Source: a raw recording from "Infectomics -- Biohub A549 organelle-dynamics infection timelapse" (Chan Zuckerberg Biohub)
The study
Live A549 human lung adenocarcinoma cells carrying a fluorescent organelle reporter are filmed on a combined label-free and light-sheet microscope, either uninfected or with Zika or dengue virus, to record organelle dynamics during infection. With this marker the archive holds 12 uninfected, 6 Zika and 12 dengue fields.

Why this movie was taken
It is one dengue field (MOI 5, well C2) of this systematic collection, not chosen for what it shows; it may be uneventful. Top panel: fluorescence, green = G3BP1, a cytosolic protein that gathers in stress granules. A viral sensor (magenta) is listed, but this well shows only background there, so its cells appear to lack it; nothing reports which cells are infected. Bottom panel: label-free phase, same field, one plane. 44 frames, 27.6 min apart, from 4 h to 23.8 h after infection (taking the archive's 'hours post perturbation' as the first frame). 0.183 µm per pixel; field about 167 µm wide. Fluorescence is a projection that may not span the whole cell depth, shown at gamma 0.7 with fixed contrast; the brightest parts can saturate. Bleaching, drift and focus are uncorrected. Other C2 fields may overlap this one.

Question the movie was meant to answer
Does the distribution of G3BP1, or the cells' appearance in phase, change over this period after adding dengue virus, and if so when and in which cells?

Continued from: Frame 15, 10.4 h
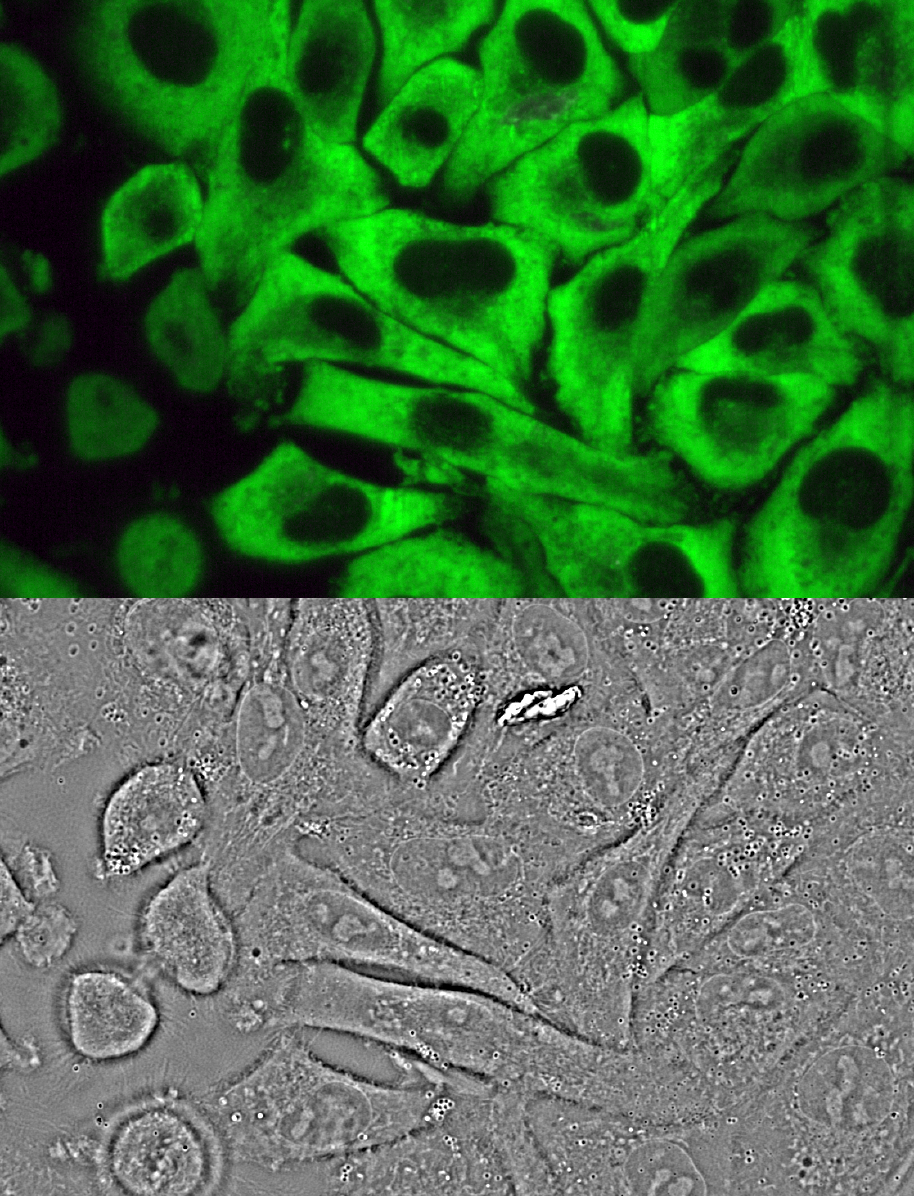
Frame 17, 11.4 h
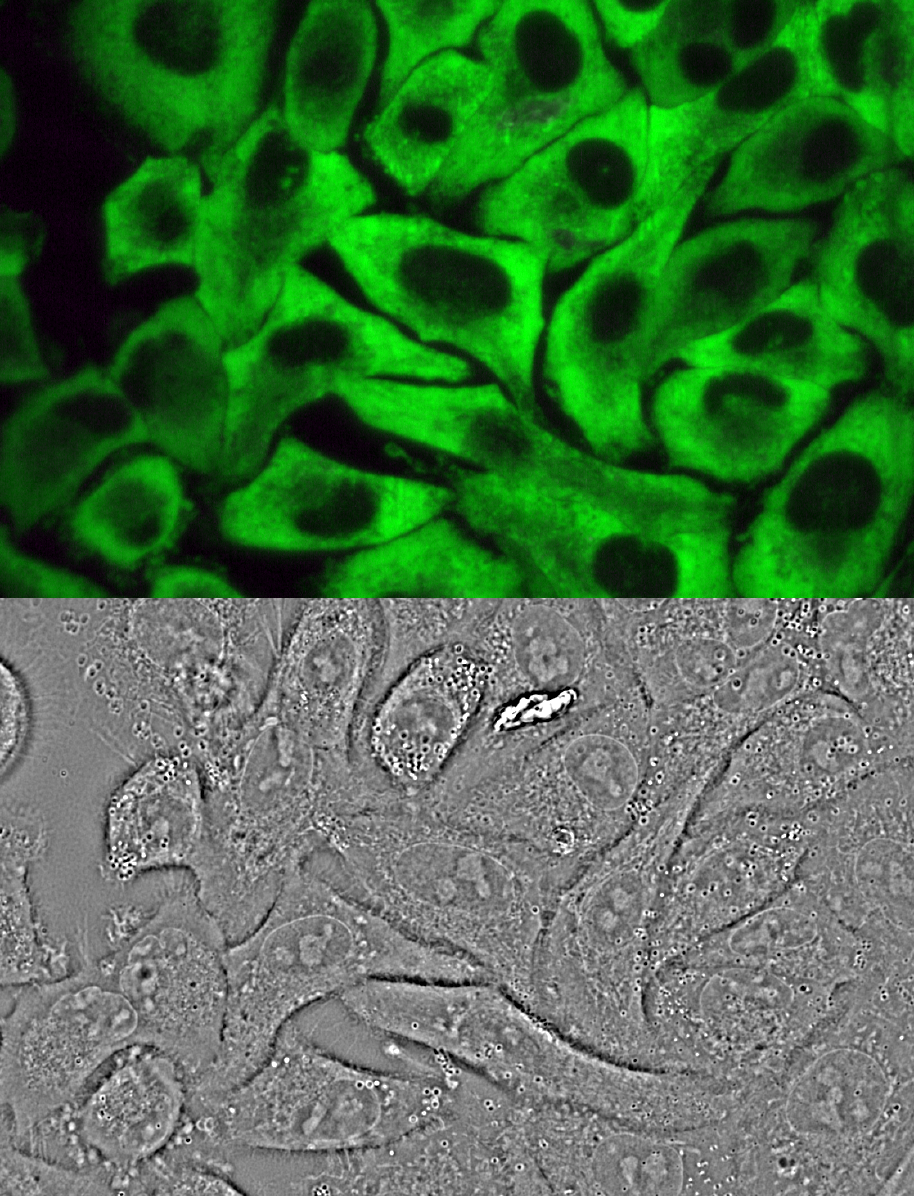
The two daughters of the polygonal cell leave mitosis, spreading from compact bodies at 10.4 h into broad sheets by 11.4 h. They regain contact with each other and the neighbouring epithelium, their nuclei enlarge and largely exclude G3BP1, and nucleoli reappear in phase, fitting resumed nuclear import and rRNA synthesis.

The rounded lower-left cell probably divided too: by 10.9 h a teardrop-shaped cell with a re-formed nucleus occupies its place, with a partner at the field edge. The visible cell then draws in its tip and keeps a blebby margin. At the left edge, a cell has become smooth and rounded amid retraction fibres, possibly another mitotic entry.

G3BP1 condensation stays off in the cytoplasm. The few foci over one nucleus beside the isolated compact cell, from 10.9 h, could be cytoplasm in nuclear folds. The central triangular cell extends a lobe where the spindle's rear withdrew, continuing ordinary motility.

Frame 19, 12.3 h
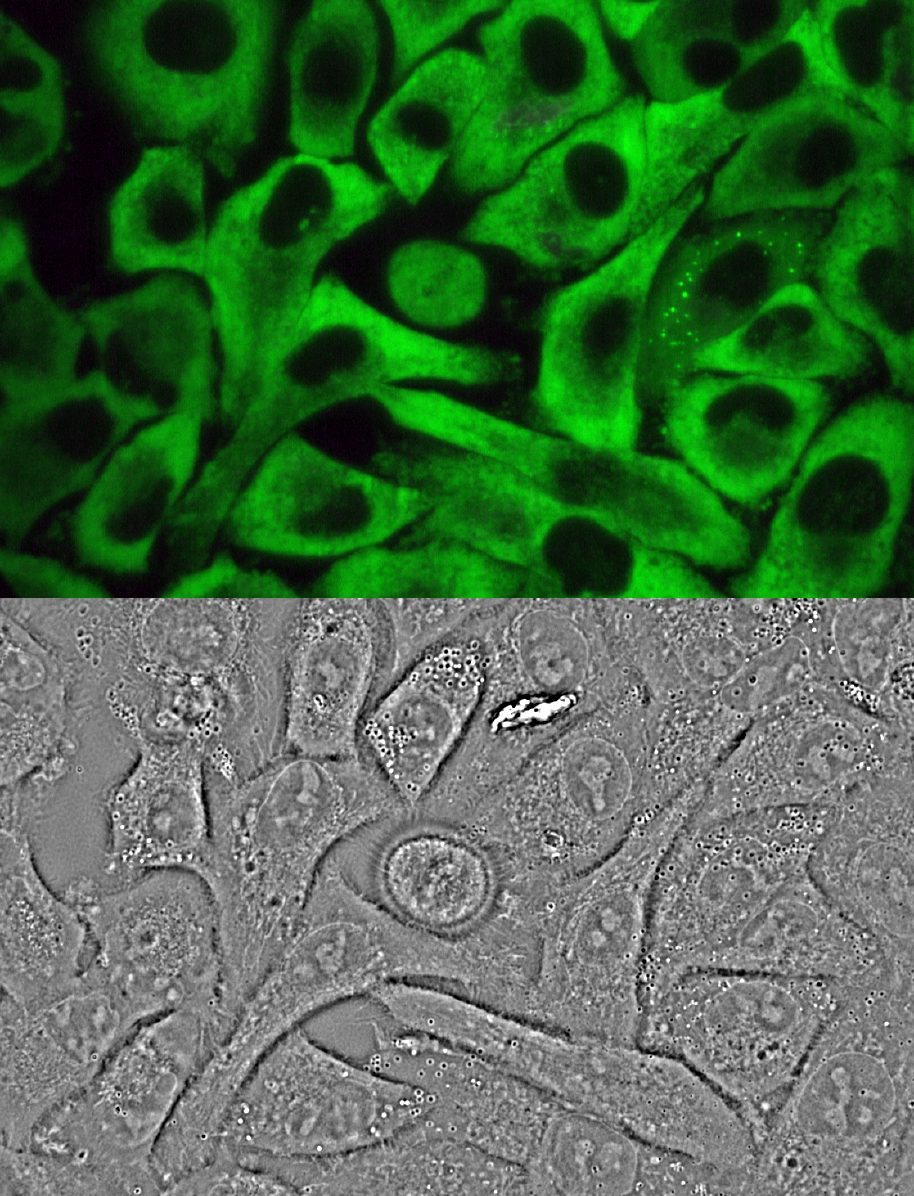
A third cell has switched on G3BP1 condensation. The flat cell to the right of the central spindle is smooth at 11.8 h, but by 12.3 h it holds many small, bright puncta around its nucleus over clearly dimmer diffuse G3BP1. This fits rapid stress-granule assembly drawing on the cytosolic pool. Touching neighbours stay smooth, so the trigger again acts cell by cell; dengue RNA sensed by PKR is one possibility, but infection is unmarked.

The central triangular cell probably enters mitosis. Still spread with a sharp nucleus at 11.8 h, it rounds to about 18 µm by 12.3 h, and G3BP1 fills its former nuclear area, fitting envelope breakdown, without granules. Its neighbour meanwhile elongates a long arm toward the lower left.

The rounded left-edge cell has respread with two G3BP1-excluding areas, probably re-formed nuclei after division. The blebby lower-left daughter flattens and elongates, completing its mitotic exit. The crowded compact cell blebs at 11.8 h, then smooths again.

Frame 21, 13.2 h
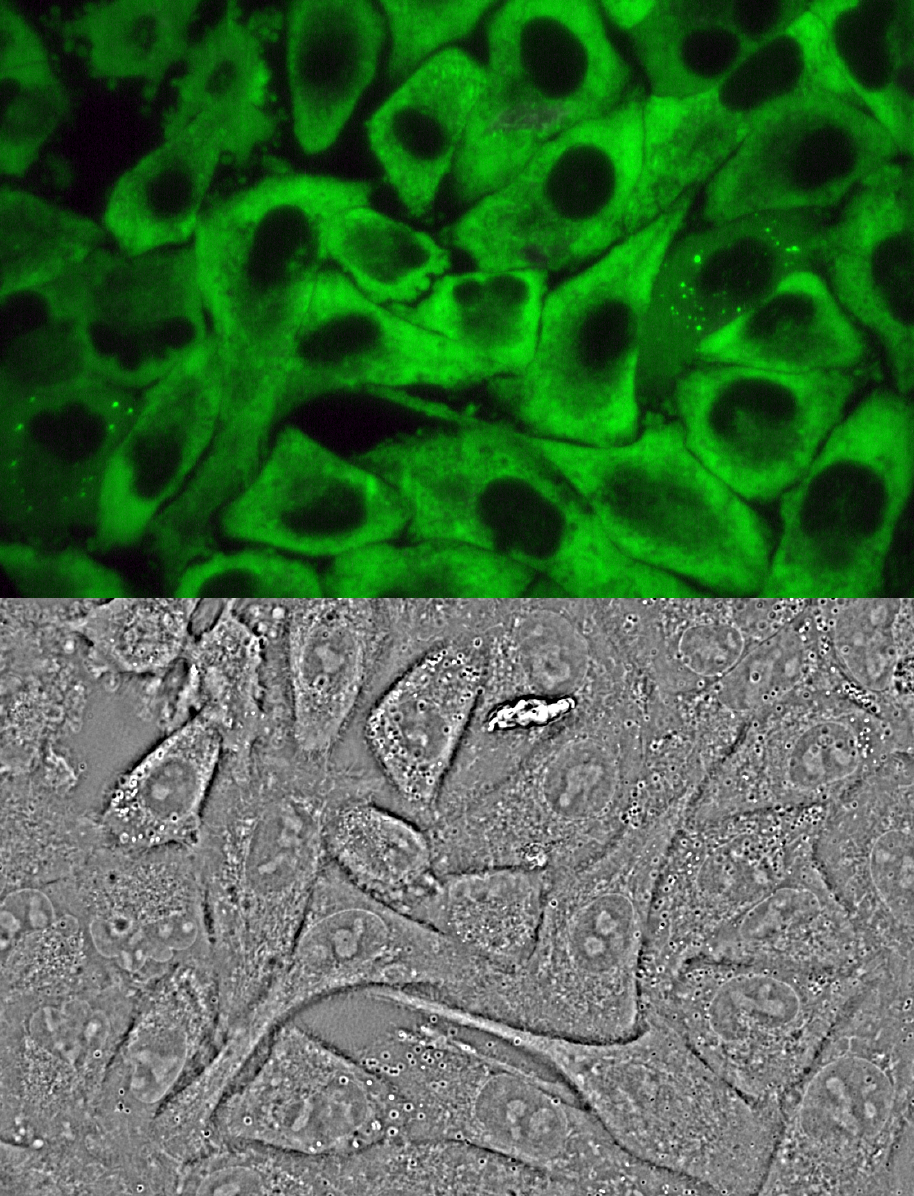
A fourth cell has switched on G3BP1 condensation. The flat cell near the lower left edge is smooth at 12.7 h, but by 13.2 h it holds scattered bright puncta around its lobed nucleus, and its cytosol is dim. The third responder keeps its granules after almost an hour, in similar number and over a still dim cytosol, which fits a translation block that persists without much further coarsening. These two episodes overlap, but the cells are far apart and most cells between them remain smooth. Local stress or PKR sensing of dengue RNA could explain both, and infection is unmarked.

The central rounded cell was mitotic: two compact daughters are separate by 12.7 h and respread by 13.2 h, with nuclei excluding G3BP1 and one margin still blebbing.

The large flat cell above the isolated compact one, probably the first responder, loses its nuclear exclusion at 12.7 h. By 13.2 h two ragged, blebbing bodies occupy its place, with small areas of G3BP1 exclusion, suggesting division, though death is not excluded. The central spindle draws its long arm into a thin tail.

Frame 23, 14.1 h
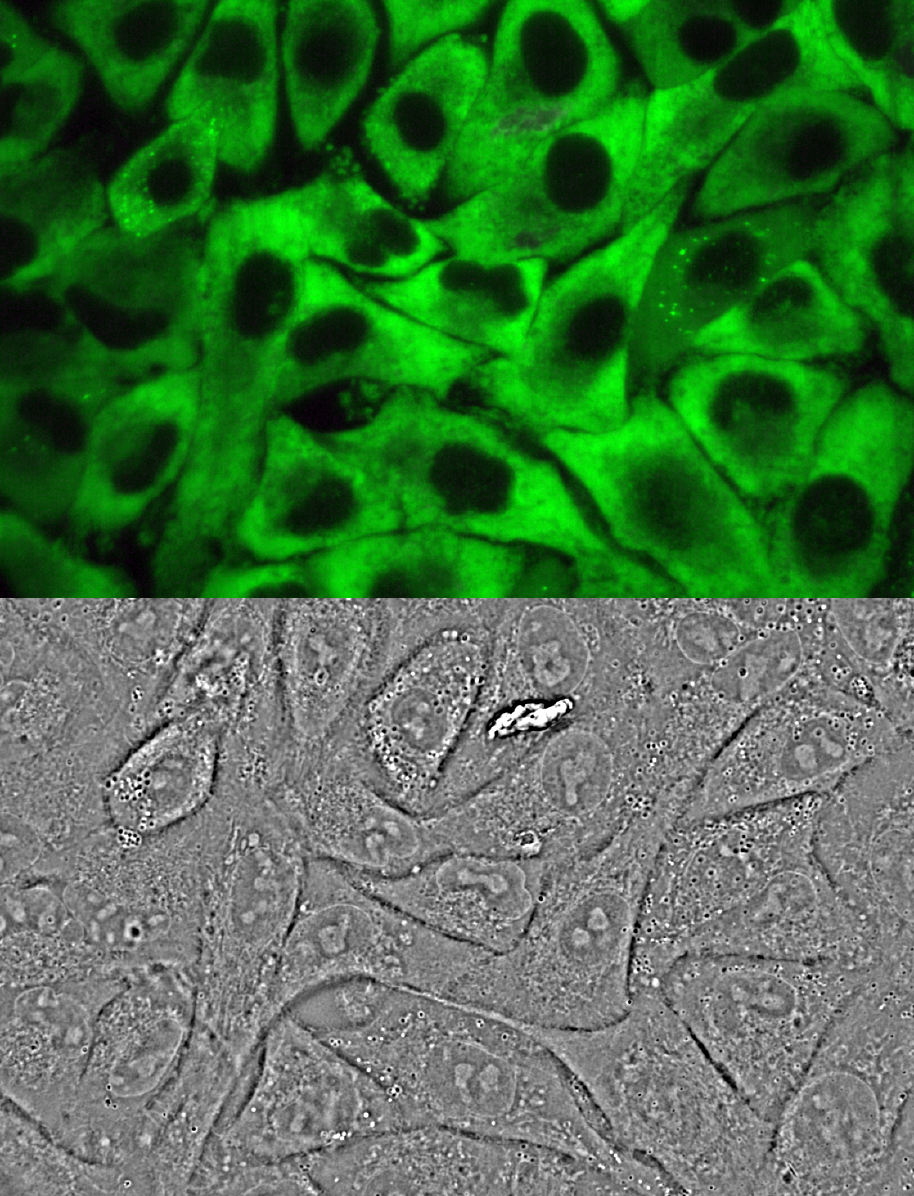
A fifth cell has probably switched on G3BP1 condensation: the isolated compact cell is smooth at 13.2 h, shows puncta near its ends by 13.7 h, and carries them through much of its cytoplasm by 14.1 h. This fits stress-granule nucleation, although diffuse G3BP1 remains fairly bright. Meanwhile, the lower-left responder retains only a few faint foci while its cytosol stays dim, so its granules are dissolving or leaving focus. The third responder still holds puncta after about 1.8 h, its longer episode suggesting a more sustained translation block. More episodes now overlap, but their link to dengue remains unproven.

The ragged pair above the isolated cell has respread with clear nuclear exclusion, confirming division rather than death. The central daughters also lose their blebs, and their lobed nuclei enlarge and exclude G3BP1 as nuclear import recovers. The flat cell below them advances into the open gap, carrying its nucleus about 10 µm. The crowded compact cell has a knobbly margin again.

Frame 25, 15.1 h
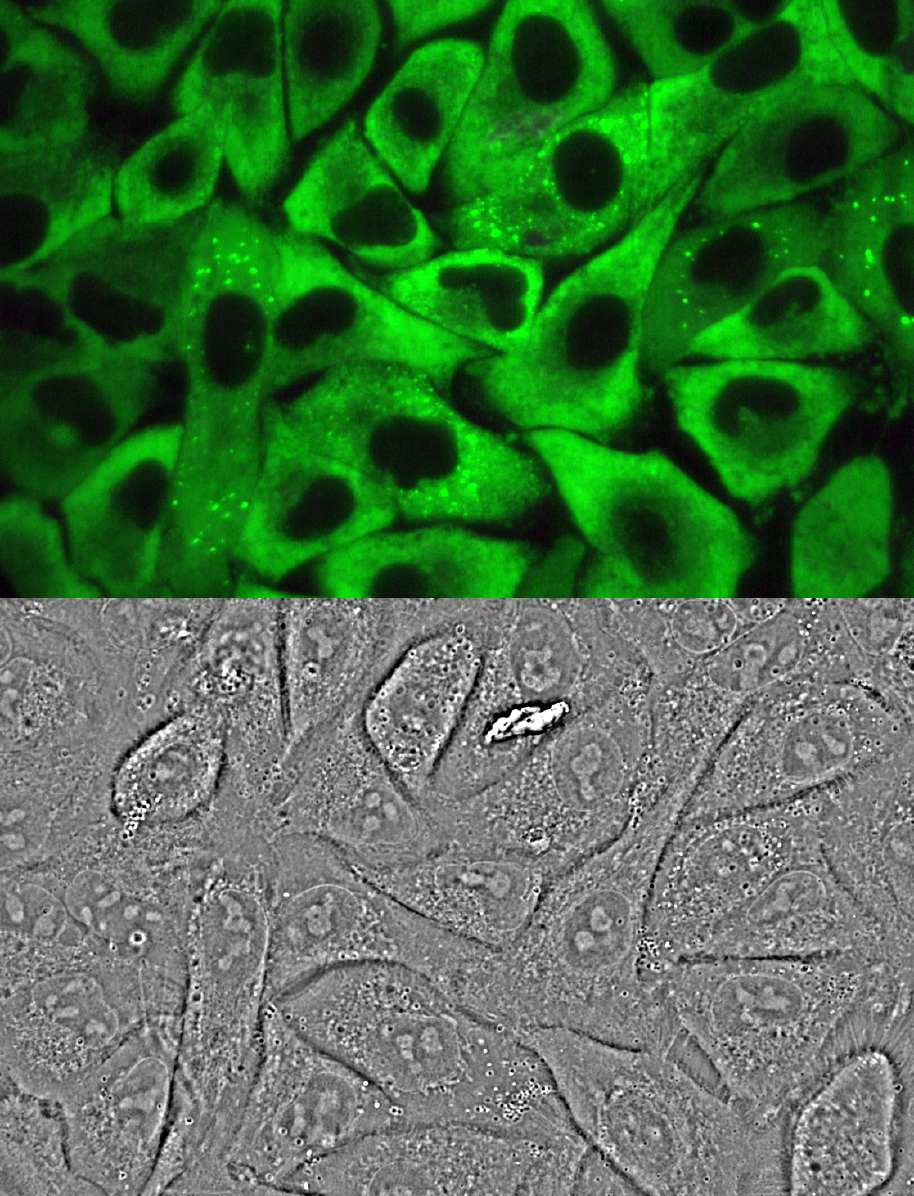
G3BP1 condensation has now switched on in four more cells within an hour, the densest burst of responses so far. The flat cell beneath the refractile debris, the lower central cell and the cell at the right edge are smooth at 14.1 h and carry puncta by 14.6 h. Their foci are larger by 15.1 h, fitting granule growth by fusion and recruitment. The long cell left of centre switches later, smooth at 14.6 h but holding bright foci in a dimmed cytosol at 15.1 h. In other work with dengue-infected A549 cells, PKR-dependent eIF2α phosphorylation appears after 12 h (PMC10653888), so PKR sensing of viral RNA fits this timing. Uninfected fields imaged the same way remain almost free of granules at this time, which argues against light or culture stress alone.

The third responder keeps its granules after nearly 3 h, while the isolated compact cell is almost smooth again, supporting its brief, reversible episode.

The lower central cell withdraws its long arm as its puncta appear. The lower-right cell contracts amid retraction fibres, and G3BP1 fills its nuclear area without granules, probably marking mitotic entry.

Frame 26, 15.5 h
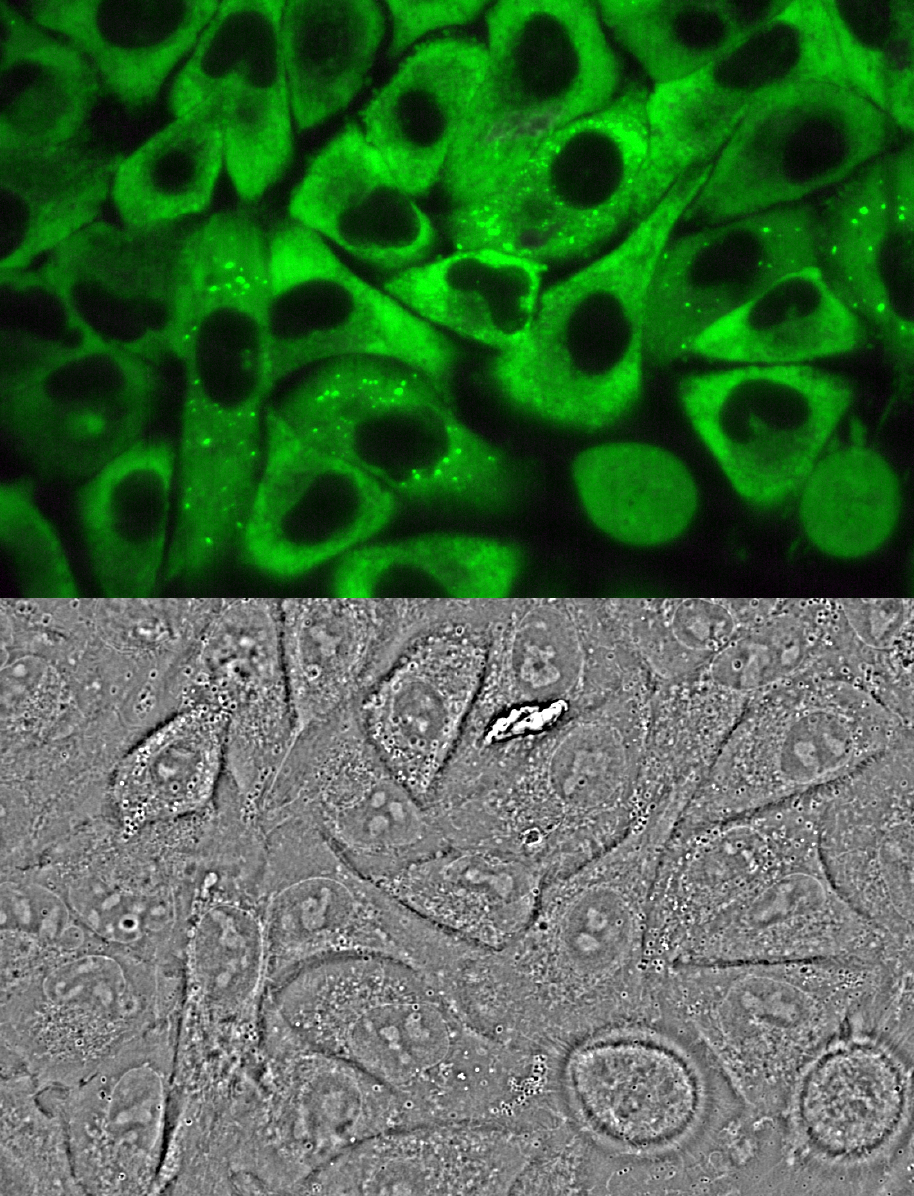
The lower central cell's stress granules are maturing. Its many puncta at 15.1 h are now fewer, distinct foci around the nucleus over much dimmer diffuse G3BP1, fitting fusion and continued recruitment while translation stays blocked. Its apparent loss of G3BP1 toward the free end may partly reflect a focus shift, since phase shows the cell still spread there. The other three cells of the recent burst keep their foci, and the third responder holds a few after more than 3 h, so several blocks are now sustained. The isolated compact cell has become smooth, and no new cell clearly responds.

The spread cell between the lower central and lower-right cells probably enters mitosis: within one interval it rounds to an oval about 22 by 17 µm, ringed by retraction fibres, and G3BP1 fills its former nuclear area. The lower-right cell rounds further into a sphere without yet dividing, consistent with early mitosis. Both lack granules, so cell-cycle entry continues beside stressed neighbours; infection remains unmarked.

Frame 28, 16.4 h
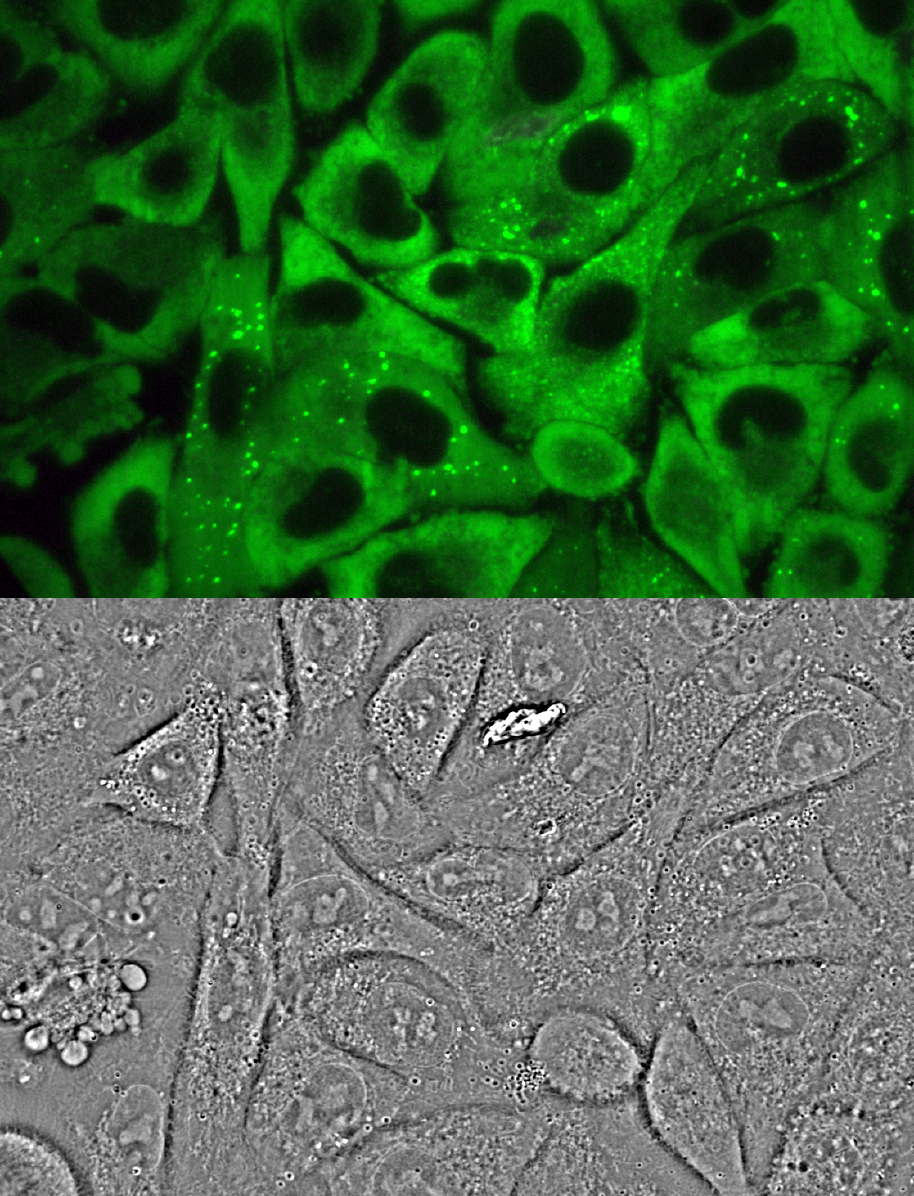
G3BP1 condensation keeps spreading. The central cell with the long tapering tail is smooth at 15.5 h, holds many fine puncta by 16.0 h and keeps them at 16.4 h, while the flat cell at its upper right switches only between 16.0 and 16.4 h, directly to bright foci in a dimmer cytosol. A flat cell at the upper left edge also carries sparse foci from 16.0 h. Most responders of the last burst keep theirs, so translation blocks are probably becoming both commoner and longer. PKR sensing of accumulating dengue RNA would fit.

Both rounded cells were mitotic: each has two daughters by 16.0 h. The lower-right pair respreads and carries a few small puncta by 16.4 h, so condensation can begin soon after division; the other pair lacks clear granules.

Near the left edge, a spread cell collapses between 16.0 and 16.4 h into a shrunken body with large spherical blebs, still holding G3BP1. It is the fourth responder, whose granules appeared at 13.2 h and had cleared by 15.1 h, so it collapses from a smooth state over an hour after its episode ended. Apoptosis is likely, but earlier ragged cells recovered, and infection is unmarked.

